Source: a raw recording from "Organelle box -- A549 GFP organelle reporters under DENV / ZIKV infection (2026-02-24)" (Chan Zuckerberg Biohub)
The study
Live A549 human lung adenocarcinoma cells, each well carrying one GFP-tagged organelle marker, were imaged in 3D every 6 h on a spinning-disk confocal. Conditions were Dengue virus, Zika virus and two uninfected replicate wells. The collection records organelle reporters and label-free phase over time under each condition.

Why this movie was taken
It is one of 8 fields of the dengue well C1 with this marker; fields of one well may overlap and are not independent replicates. Left: GFP-tagged MAP4, a marker for microtubules, as a maximum projection that may not span the cells' whole depth, shown with gamma 0.7 and fixed contrast; the brightest parts can saturate. Right: label-free phase of the same field, one plane. There are 4 frames, at 0, 6, 12 and 18 h after the first; filming began a few hours after virus was added, dose not given. Scale 0.352 µm per pixel. No channel reports which cells are infected, and cells can move, divide or detach unseen between frames. Bleaching, drift and focus are not corrected. Zika and uninfected movies share this layout.

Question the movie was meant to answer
In a dengue-exposed well, what happens over 18 h, if anything, to the MAP4 signal and to the cells' shape, number and arrangement?

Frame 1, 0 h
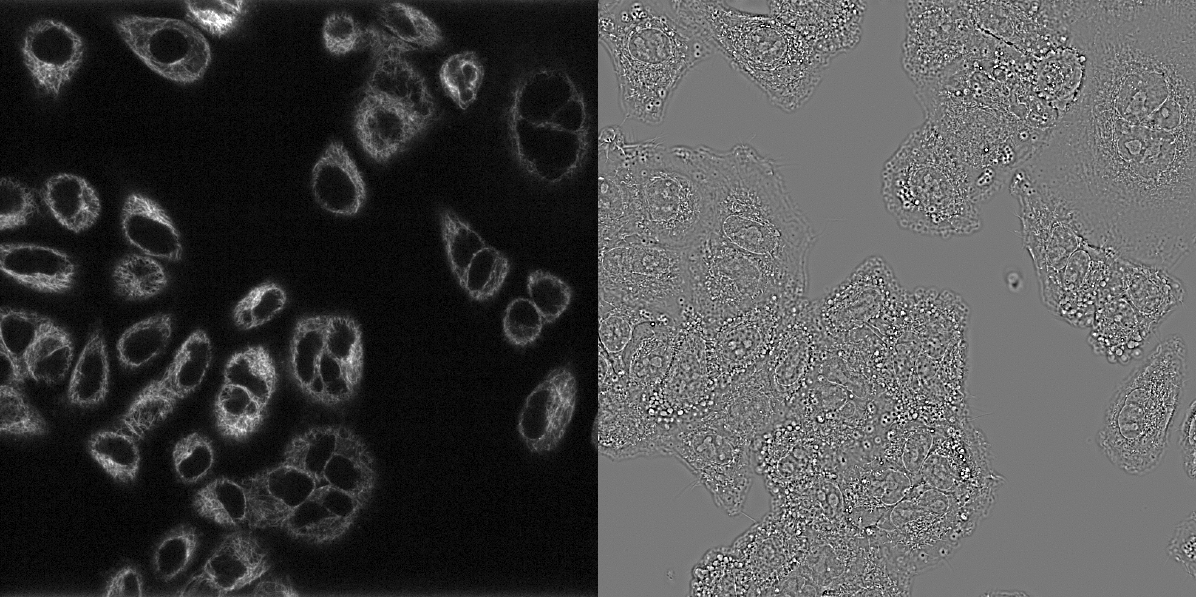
These A549 lung epithelial cells are attached and spread in cohesive islands, with an intact interphase microtubule network a few hours after dengue virus was added. MAP4 binds along microtubules and stabilizes them, so its GFP tag traces the tracks on which dynein and kinesins position the nucleus, ER, Golgi and vesicles. Dengue replicates on remodelled ER membranes, usually around the nucleus, and in other work flaviviruses depend on or rearrange the cytoskeleton. The experiment asks whether this network or the cells' form changes as infection could proceed.

Here MAP4 fibres weave a cage around each nucleus, which excludes the marker, and are often densest on one side, probably near the centrosome and Golgi. That asymmetry is common in healthy A549 cells, so it is not evidence of infection. Phase shows broad, thin margins reaching well beyond the MAP4 signal; the projection probably misses the flattest cytoplasm, so the gaps between cages are not gaps between cells. Many cells carry refractile granules, probably lipid droplets or vesicles. One very large, faintly labelled cell seems to hold several nuclei or a lobed one, so ploidy and expression vary already. I see no clear mitotic spindle and no widespread rounding; which cells are infected is unknown.

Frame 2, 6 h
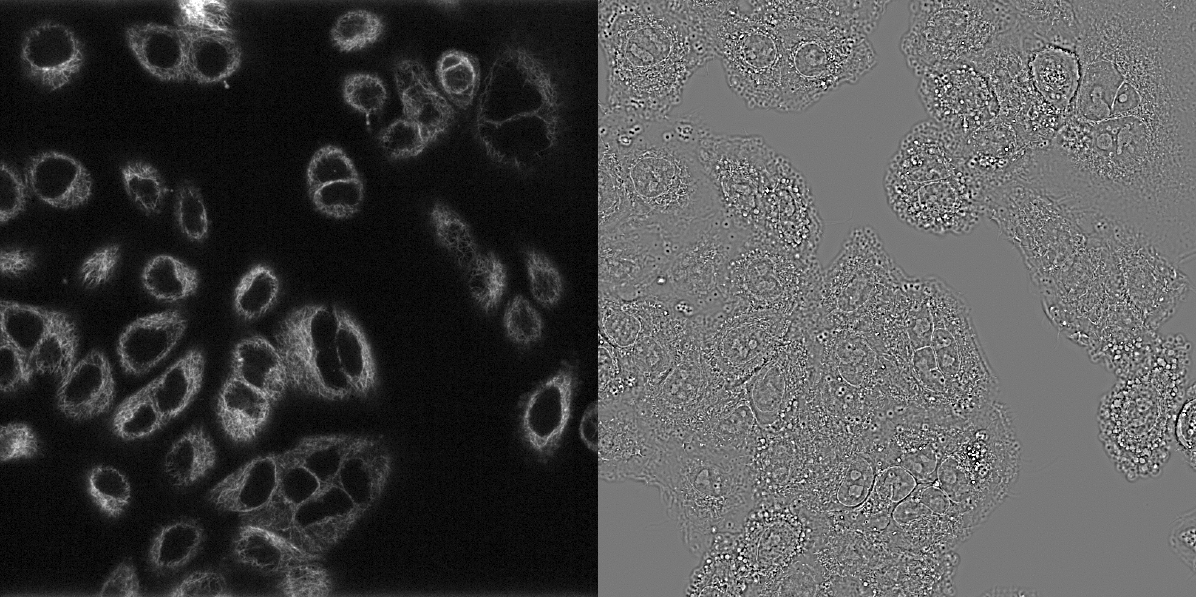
The dengue-exposed cells are still spreading, moving and dividing, and their microtubule network stays intact. MAP4 fibres remain continuous around the nuclei, with no general collapse, bundling or loss of signal. In several cells the network fans out further, notably in a nuclear group at the edge of the large island. That island's free margin has advanced by about 9 µm into open space, as expected of healthy spreading epithelium.

The clearest sign of division is at the island's upper border, where one large nucleus has been replaced by two smaller cells, with a tiny MAP4 spot between their cages. It is probably the midbody, the bundle of microtubules left when a cell splits. A cell at the top has gained a close partner, and a MAP4-positive, refractile stub lies beside the pair; another small cell in the upper cluster carries a similar stub. These fit midbodies or their remnants too. Near the upper gap one cage now holds two nuclei pressed together, which could be recent daughters or a binucleate cell. No spindle is visible, so the divisions themselves fell between frames.

The previously isolated cell at the right now touches its neighbours. A few fibre patches lack a nuclear hole, probably because the projection catches only part of those cells. None of this identifies infection: early replication could proceed without changing this marker.

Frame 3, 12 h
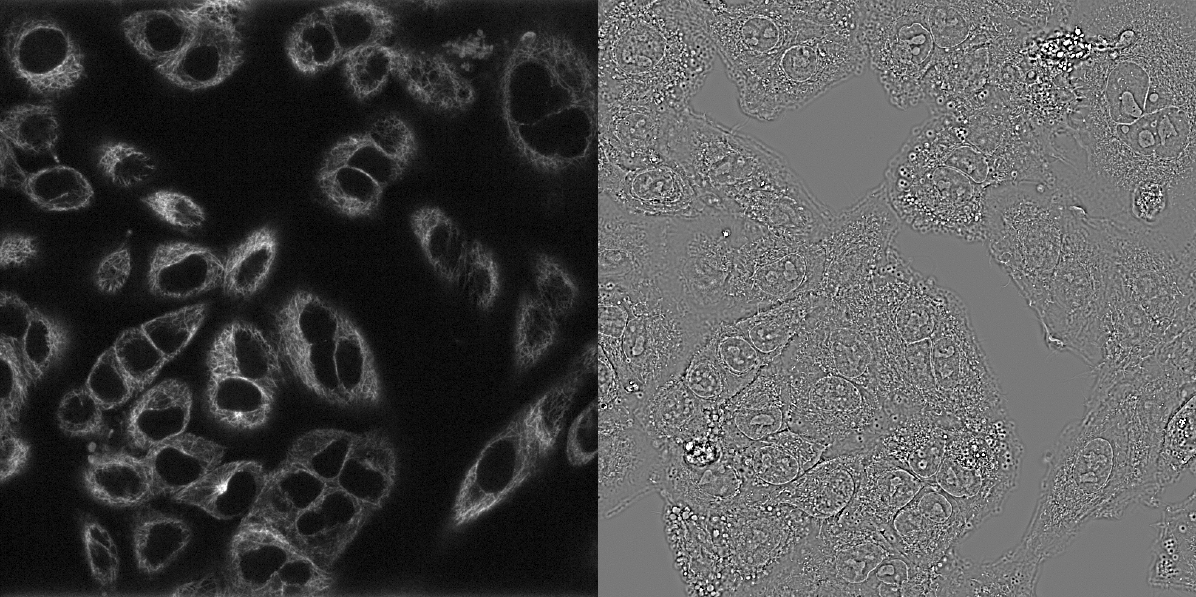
Most cells in this dengue-exposed field keep spreading with intact microtubules, and some have just divided, but a few now appear to be dying. At the upper right, close to where a compact, sharply outlined cell sat at 6 h, lies a shrunken, highly refractile mass whose MAP4 signal is grainy rather than fibrous. A second dense clump has appeared at the lower left of the main island, beside smooth, fibre-free MAP4 blobs. Both fit apoptotic fragmentation, in which the microtubule array breaks down and cytoplasm buds off, though debris could have drifted in. A third granular body, about 11 µm wide and almost without MAP4, sits at the lower margin of the giant cell and could be another remnant. Dengue can kill cells, but an uninfected field of this series shows a similar granular mass, so a few deaths are not a viral signature.

Division continues alongside. Two cells at the left are joined by a MAP4 thread with a bright spot, probably a midbody, and another cell trails a thin process tipped by a MAP4-positive, refractile dot, probably a midbody remnant. Survivors remain motile: the island has bridged to the cells across the upper gap, splitting the open space, and a granular cell at the right, probably the same one, is now flatter and elongated, its MAP4 fibres aligned along its length. Bright MAP4 foci beside two nuclei probably mark microtubule-organizing centres. There is no field-wide network collapse.

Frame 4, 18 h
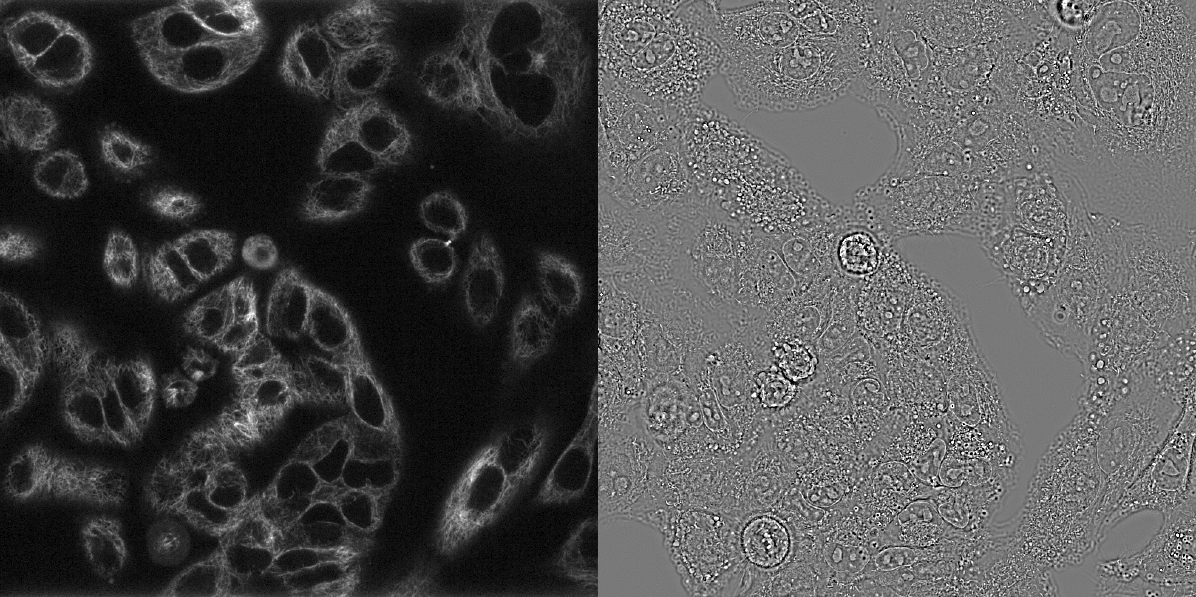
The dengue-exposed cells are still dividing, with interphase microtubules intact across the field. At the right, one cage has apparently become two, with a bright MAP4 spot between them that probably marks the midbody, the microtubule bridge left by cytokinesis. Inside the main island, two small rounded cells sit side by side, each with a short, bright MAP4 bundle, probably daughters just after division. Their surfaces are knobbly, as in some dividing pairs of an uninfected field in this series, though early death cannot be excluded.

Two more cells have rounded up. The lower one, about 18 µm across, is probably in metaphase: short MAP4 streaks lie within a dim disc, and phase shows a central granular bar crossing them that fits aligned chromosomes. The upper one is smaller, about 14 µm, with bright, diffuse MAP4 around a dim centre and no spindle. Mitotic cells here and in uninfected fields are larger, and their MAP4 outside the spindle is dimmer, so this cell may be shrinking and dying, although a mitotic cell with its spindle out of view is possible.

The dense masses seen at 12 h are no longer there, so they probably detached or drifted away; a refractile body at the top edge could be a remnant. Surviving cells keep closing the gaps, and their nuclei are more crowded. The sister pair beside the upper gap is strikingly granular again, as it was at 6 h, so this is a fluctuation in granules, cell height or focus rather than a new state. None of this shows a dengue effect without infection labelling.

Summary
MAP4 binds and stabilizes microtubules, the tracks that organize organelles and, at mitosis, are rebuilt into a spindle. At 0 h the A549 cells have an interphase network caging each nucleus. By 6 h the cages are still fibrous, some fan out further, the main island's free edge has advanced about 9 µm, and new pairs with MAP4 spots or stubs beside them, probably midbodies, point to divisions between frames. By 12 h spreading cells have bridged the upper gap, a cell on the right is elongated with aligned fibres, and further midbody-like bridges are present. Two refractile masses, with grainy or smooth MAP4 nearby, suggest sporadic death, and a third granular body nearly lacks MAP4. By 18 h open space has shrunk and nuclei are more crowded. One rounded cell is probably in metaphase, one pair shares a probable midbody, and a small knobbly pair are probably daughters. Another small, bright, rounded cell without a spindle may be dying. The 12 h masses are no longer recognizable, though a refractile body at the top edge could be a remnant. Interphase microtubules persist throughout.

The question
Partly. From 0 to 18 h there is no general collapse, bundling or obvious loss of MAP4. Labelled networks widen from about 21 to 31% of the field, while mean signal within them falls by roughly 15%; in three uninfected fields it falls by about 8 to 12%, so thinner spreading, bleaching or focus could account for most of it. Cells cover about 65, 74, 83 and 86% of the field at successive times. The uninfected fields also gained cover (69 to 80%, 67 to 97%, 40 to 69%), as did another dengue field (73 to 94%) and a Zika field (69 to 85%), so closing of gaps is ordinary growth and spreading at this resolution. Cell number probably rises, but cells cross the field edge and dense regions resist counting. Division and granular masses also occur in uninfected fields. Nothing here is therefore distinctive of dengue, but infection is unlabelled, few fields were compared and filming ends early, so a subtle or late effect remains possible.

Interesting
1. A giant cell at the upper right, with several nuclei or one lobed nucleus, persists in all frames without visibly dividing, its voids separated by MAP4 strands; at 18 h a bright MAP4 aster sits between them, probably a centrosome. Failed cytokinesis or polyploidy is likely; fusion is possible. Its presence at 0 h argues against a late viral effect. Confidence is moderate; membrane and DNA labels with dense time-lapse would test it.

2. Freestanding rounded cells are conspicuous only at 18 h in this field, but uninfected fields show spindles or separating daughters at every time sampled. With frames 6 h apart and mitosis much shorter, chance is the simplest reading; confidence in any dengue-linked mitotic delay is low. Imaging every few minutes with a histone marker, phospho-histone H3 and cleaved caspase-3, in infected and control wells, would test it.

3. The sister pair beside the upper gap is strikingly granular at 6 h, smoother at 12 h and granular again at 18 h. Dengue-induced autophagy depletes lipid droplets in other work (PMC3185800), so more granules would not be the simple prediction, and many cells had them at 0 h. Cell height or focus could also explain it. Confidence in a viral link is low; stain lipid droplets, lysosomes and dengue NS3 or double-stranded RNA together.

